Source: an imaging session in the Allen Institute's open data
# Nine somatostatin cells that answer to the legs, the eyes and a film

For an hour, nine inhibitory neurons in a mouse's primary visual cortex were shown flashed photographs, and most of them barely stirred. Then a film began, and seven of the nine gave signals about five to twenty times larger than their best photograph had drawn. The small responses of the preceding hour were orderly all the same, and much of their order came from the animal. They nearly quadrupled when it ran. A sideways shift of the eye, about the size of one ordinary eye jump, largely rearranged which pictures the cells preferred. Replacing one picture with another, the event this mouse had been trained to report, strongly excited just one of the nine.

## The cells and the experiment

Somatostatin (Sst) cells are one of the main classes of cortical inhibitory neuron. Other work has shown that they collect excitation from many nearby pyramidal cells and return inhibition mainly to dendrites. The excitatory synapses they receive strengthen during a burst, so sustained input recruits them better than single spikes do. They respond well to large stimuli and help the surroundings of a stimulus suppress the response to its centre (Adesnik and colleagues, 2012). They inhibit, and are inhibited by, a second class of interneuron, the VIP cells.

The nine cells here, called A to I, lay 275 micrometres deep, in or near the lower part of layer 2/3, within about 300 micrometres of one another. They were watched through a fluorescent calcium indicator in a 165-day-old male mouse, head-fixed and free to run on a disc. The mouse had learned, with other pictures, to lick for water when a repeating picture changed. On this day the spout was withdrawn and it only watched. The eight pictures were still fairly new, having been used in just one earlier session.

Each picture appeared for a quarter of a second, followed by half a second of grey, and repeated until another took its place. The hour held 4,620 flashes, 355 changes and 181 gaps where a flash was left out. Five minutes of grey came before and after. Ten showings of a 30-second film ended the session.

A signal is a cell's fluorescence above rest, after removing the glow of the surrounding tissue and stray screen light; a response is its rise from just before a flash. Both are percentages of the total resting light at that spot, mostly background, so they understate the cell's own brightening severalfold. They are not spike counts: the indicator exaggerates bursts and can miss sparse firing. Ranges in brackets are 95% confidence intervals. All measurements come from this one session in one mouse.

## The film recruits cells that the pictures barely touch

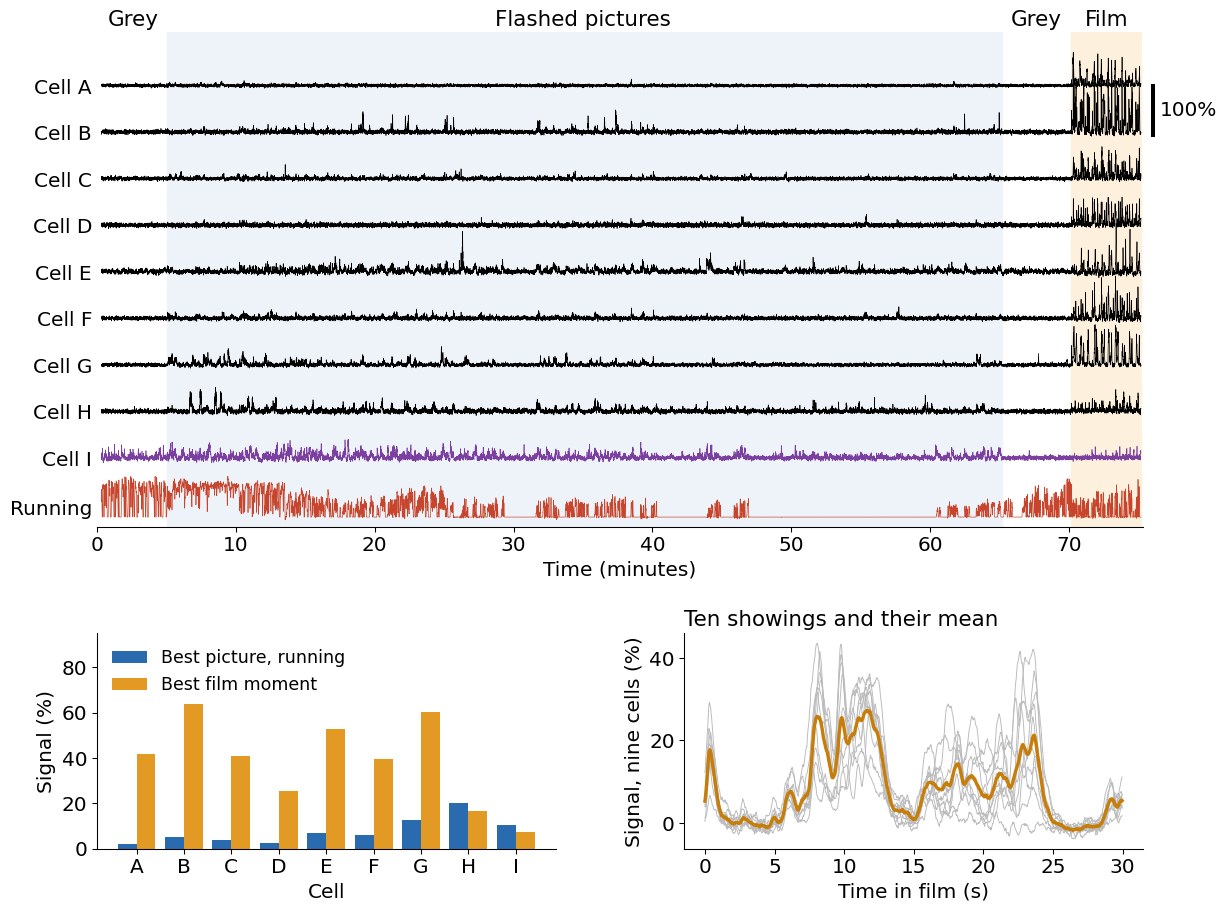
All nine cells responded to the pictures and distinguished among them, but weakly. During running, the typical cell reached 6% for its best picture. At its best moment in the film it reached 41%, with both favourites chosen on one half of the trials and measured on the other. Cell A was the extreme, giving 2% to its best picture and 42% to the film. Cells H and I were the exceptions, responding about as well to either, even allowing for their having dimmed. The film took up 7% of the session yet held 74% of the time that cells spent above a 20% signal.

The film's drive depended on the scene. Each cell repeated its own time course from one showing to the next, with correlations of 0.33 to 0.72, where chance stayed at or below about 0.15. For roughly 30% of the film the group sank back almost to rest.

Alertness is unlikely to account for the difference. The pupil was about a fifth wider during the film than during running with pictures, but flashes seen with nearly as wide a pupil drew no larger response. The film raised the average signal more in the stationary mouse than the pictures did in the running one. Slow changes in focus do not explain it either: against pictures from the last part of the hour alone, the same seven cells favoured the film by 4.6 to 20 times.

An obvious mechanism is that continuous input gives the strengthening synapses, and the calcium, time to build up. That probably contributes, since the signal was still climbing when each flash ended. It cannot be everything. Within about a quarter of a second of the film starting or restarting, the group had already risen by 11%, against 2% at the same point in an average flash during running and 4% for the most effective picture. Motion, contrast or scene content may matter as well.

So may familiarity. Sst cells in layer 4 respond more to familiar gratings than to new ones (Hayden and colleagues, 2021), and because the film routinely closes these sessions it was probably better known than the pictures. This session, in which the film came only at the end, cannot separate those causes. It does show that a cell which looks nearly blind for an hour can be among the most reliable visual responders in the field.

## Running raises the response, and stopping removes the boost within about a second

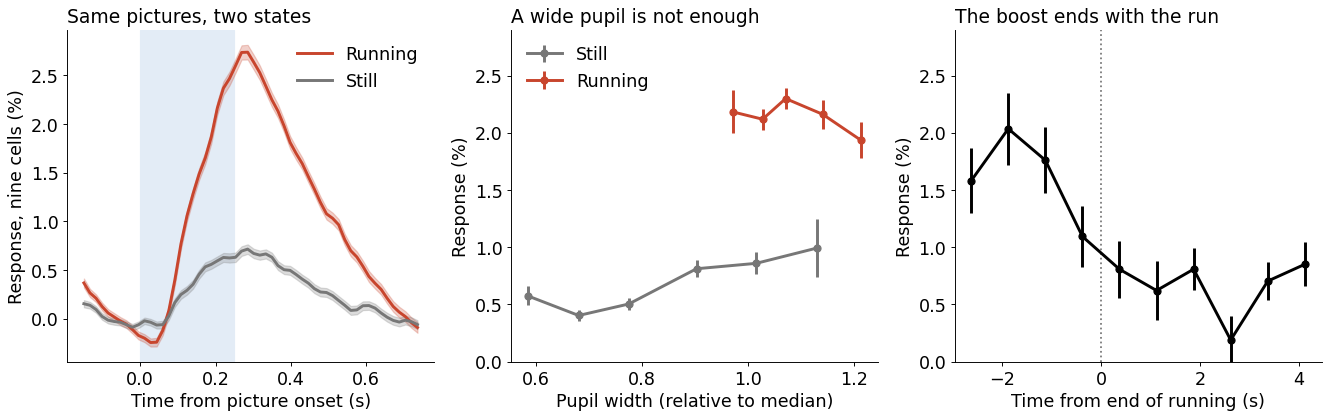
The response to a flash began after about 80 milliseconds and peaked at 280. Averaged over all cells and pictures it was 2.2% when the mouse ran and 0.6% when it stood still, a factor of 3.7 (3.2 to 4.3). Every cell showed the increase. The mouse ran most at the start of the hour, but comparing the two states within the same quarter-hours still gave a factor of 3.1.

The effect resembled a switch more than a speedometer. Creeping at 1 to 5 centimetres per second already gave a response of 1.8%, and everything from 5 to more than 30 centimetres per second gave between 2.0 and 2.4%. The first flash of a new run received the full boost. Across 45 stops, the response began to fall as the mouse slowed, from 1.8% to under 1% in the first second and a half of stillness, while the pupil had narrowed by only 4%.

Arousal, judged by pupil width, did explain a part. In the stationary mouse, responses rose from about 0.5% with a narrow pupil to about 0.9% with a wide one. With picture, pupil width and eye position all matched, running still multiplied the response by 2.2. It also raised responses to matched moments of the film, by a factor of about 1.6.

For most cells, running did little without something to see. On the grey screen it raised the average signal of cells A to H by only 0.14 percentage points. Cells E and I each gained about 2 points, but their signals also tracked movement of the brain, so those shifts may not be wholly neural.

A well-known circuit model holds that running excites VIP cells, which silence Sst cells. Earlier studies found that running weakly suppresses Sst cells in darkness, or leaves them unchanged, but enhances their visual responses (Pakan and colleagues, 2016; Dipoppa and colleagues, 2018). These cells show that enhancement, although they largely lack the rise on a grey screen that Dipoppa and colleagues saw. The likely mechanism is that running strengthens the visual responses of pyramidal cells, and that their pooled excitation outweighs any extra inhibition from VIP cells. The quick ending points to a signal closely tied to movement, or to arousal that changes faster than the pupil.

## A shift of the eye rearranges the picture preferences

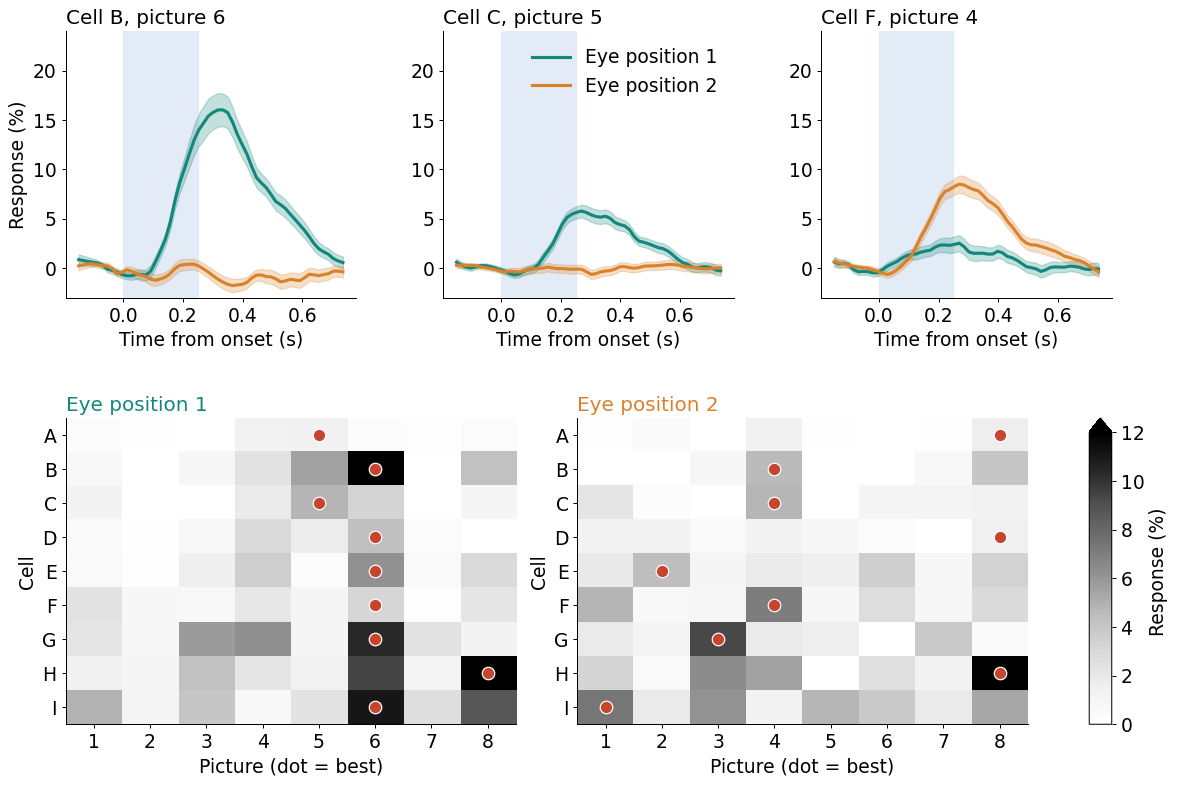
The mouse made about 440 saccades, or rapid eye jumps, during the hour, mostly sideways and nearly all around times of movement. The same photograph therefore fell on different parts of the retina at different times. Positions 1 and 2 in the figure are the outer thirds of the horizontal eye positions held during running. They lie about a fifth of a pupil's width apart, very roughly 6 to 11 degrees. Running speed and pupil size were similar at both.

With the eye in position 1, picture 6 was the best stimulus for six of the nine cells and drew an average response of 6.7%. In position 2 it was the best for none and drew 1.4%. Cell B, the most striking case, went from 12.5% to no response at all. Other pictures gained: cell F's response to picture 4 rose from 2% to 7%. Averaging over gaze thus hides some of the pictures' power. With both picture and eye position at their best, chosen on separate trials, the typical cell reached 11% rather than 6%, still far short of the film.

At either position the preferences were repeatable. A cell's profile across the eight pictures correlated at 0.78, on average, between separate sets of trials. Between the two positions it correlated at only 0.23. Cell H alone kept its profile largely intact. The overall response changed little, from 2.5% to 2.1%, and single cells moved in opposite directions for different pictures. Cell C lost its response to picture 5 while more than doubling its response to picture 4. A simple change in excitability would not do that.

The rearrangement was quick. When the eye moved during a series of identical flashes, responses only a second and a half apart changed by 97% (73 to 125%) of the amount predicted from other parts of the session. Slow drift cannot produce such steps. Single flashes remained noisy: picture identity predicted 11% of their variation in held-out trials, and adding eye position raised that to 15%. The film showed the same dependence. At a given moment, the pattern across the nine cells was more alike between showings when the eye was in the same place than when it was far away, with correlations of 0.68 and 0.46.

The probable mechanism is plain geometry: the eye carries a different patch of the photograph into the region that each cell's inputs see. The size of the effect is the surprise, because Sst cells are often described as averaging over a wide area. Here a preferred picture was largely a preferred picture at one direction of gaze. That several cells lost picture 6 together suggests they draw on overlapping groups of pyramidal cells. Their receptive fields were not mapped, so this remains an inference.

## Eight cells barely register a change of picture

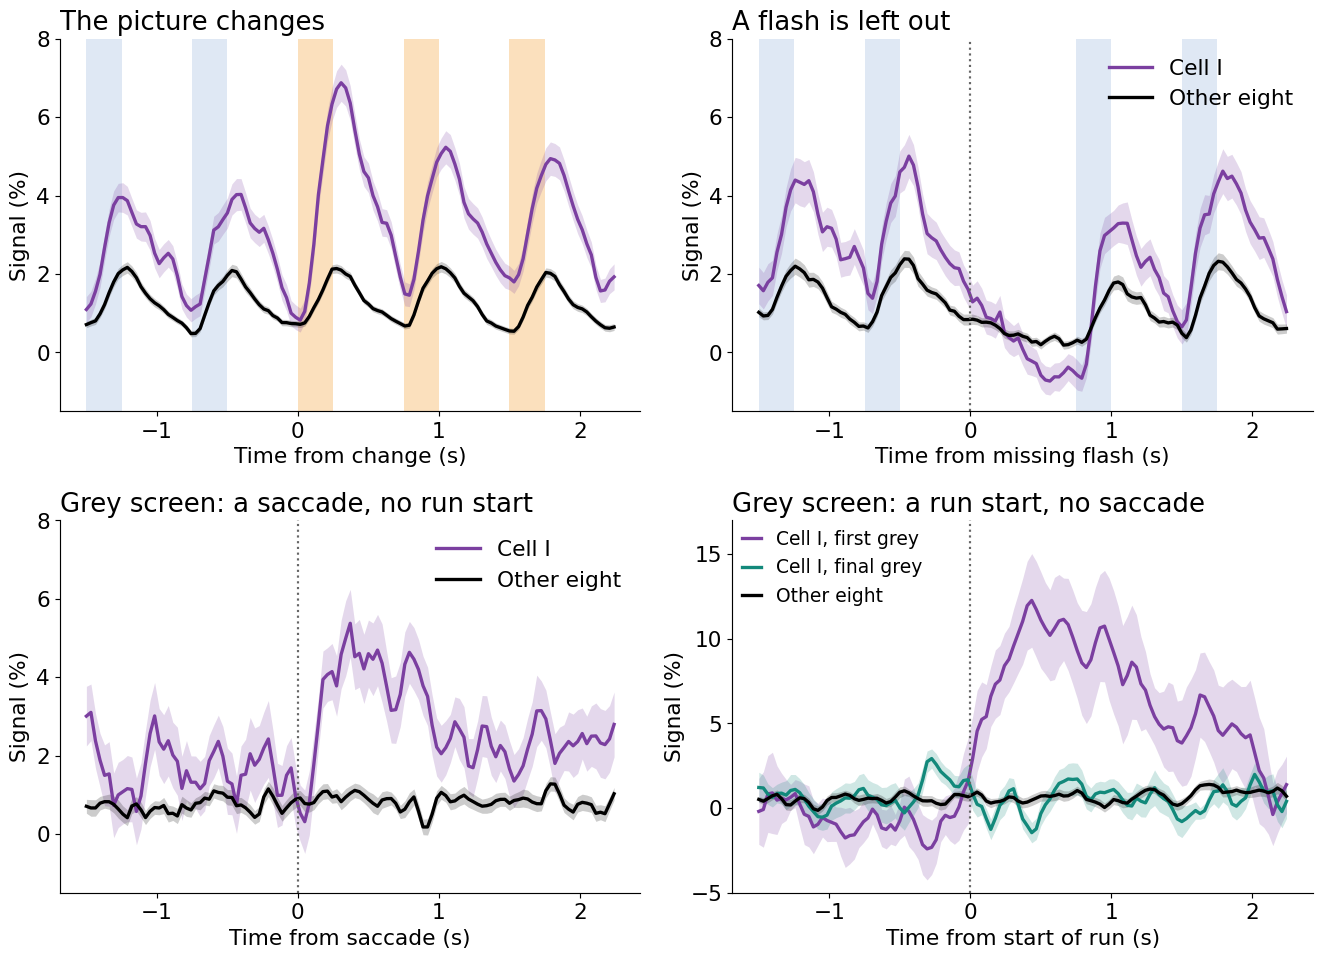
As a group, cells A to H treated a new picture like a repeated one. Their mean response was 1.14% to a change and 1.16% to the same pictures repeated in the same running state, a difference uncertain by about 0.2 percentage points. The average hides small departures. Cell C responded less to a change than to a repeat, 0.1% against 0.8%, and cell E's signal lingered longer after one.

The tissue around them was not indifferent. Its glow, presumably from the branches of many Sst cells and from cell bodies out of focus, responded 1.5 times (1.4 to 1.6) as strongly to a change as to a repeat. The eight cells showed no excess beyond that glow, but they may not speak for the whole local Sst population.

Nor did the eight tire. During running, responses from the ninth flash of a picture onward were 93% (81 to 108%) of those to the second, third and fourth. One guess is that pyramidal input weakens with repetition while inhibition onto the Sst cells weakens too; neither was recorded here. When a flash was left out, no cell answered the omission; the signal simply decayed until the next picture arrived. This contrasts with VIP cells in the same task, whose activity can climb through the gap when the pictures are familiar (Garrett and colleagues, 2020).

A change made by the mouse's own eye had more effect on these eight cells than a change on the screen. During running, a flash arriving within half a second after a saccade drew an extra 0.7 percentage points (0.4 to 1.0), on top of a usual 1.9%, after allowing for speed and where the eye had landed. Fresh input to the retina is an unlikely explanation, since an entirely new picture gave no such boost. A brief rise in excitability linked to the movement, or to the burst of alertness around it, fits better.

## One cell signals picture changes and the mouse's own movements

Cell I behaved differently. Its response to a changed picture was 4.9%, against 2.2% for a repeat, a factor of 2.2 (2.0 to 2.5). Most of the excess was gone by the next flash. It appeared in both halves of the hour, in the stationary mouse as well as the running one, and on changes with no saccade nearby. No reward was on offer. The cell did not respond to a missing flash, so it is no general detector of surprise.

It was also the only cell with repeated large transients on the grey screen. It produced 15 above 15%, all but one in the opening five minutes, while the other eight together produced one. Nine of the 15 came within a second after a saccade, but ten came as a run began, and the two events often coincided.

Each seemed to count. Across 85 saccades on grey its signal rose by 3.8%, and across the 49 that fell away from the start of a run it still rose by 2.5%. The other eight cells, on average, did not respond. In the opening grey period, eight runs that began without a saccade raised cell I's signal by 11%, although the brain also shifted at those moments. By the final grey period, when the cell had dimmed to less than half its starting brightness, the rise at run starts had gone and the saccade response was weaker.

Saccade responses are known in this class: 22% of Sst cells were excited or suppressed around saccades in a large survey (King and colleagues, 2023). What stands out here is the combination in one neuron of movement responses, a change response and a comparatively weak response to the film. Quickly adapting inputs could produce all three, by favouring abrupt events over continuous stimulation. The saccade response could come from a copy of the motor command, a burst of arousal, or the edge of the screen sweeping across the retina.

Inhibitory subtypes defined by their genes differ in how they follow brain state (Bugeon and colleagues, 2022), and cell I may belong to a different subtype from its neighbours. With one cell and no molecular identity, that is a guess.

## The film drives the cells together

During the film the average correlation between pairs of cells was 0.35. Even the departures from each cell's usual film response were shared, at 0.28. Running accounted for little of that; shifts of gaze or fluctuations in common pyramidal input may supply the rest.

On the grey screen the average correlation was 0.01. That says little about whether the cells fire together at rest, because in six of the nine about nine-tenths or more of the resting variation was measurement noise.

Nearer cells tended to follow the film more similarly. Their average responses correlated at 0.42 for pairs less than 150 micrometres apart and 0.26 for more distant pairs, as expected if neighbours sample overlapping pyramidal cells. The evidence is thin, however. It leaned on a few cells, and picture preferences showed no such trend. The closest pair of all, A and I, sat about 35 micrometres apart and were the strongest and weakest in their preference for the film.

Taken together, most of these cells behave like a local gauge of strong visual drive. They are quiet without a stimulus, largely indifferent to repetition, amplified by movement and sensitive to exactly what falls on their patch of retina. If their calcium reflects their output, the inhibition they send to nearby dendrites is turned up with each run and redistributed with each glance, even when the picture on the screen stays the same.

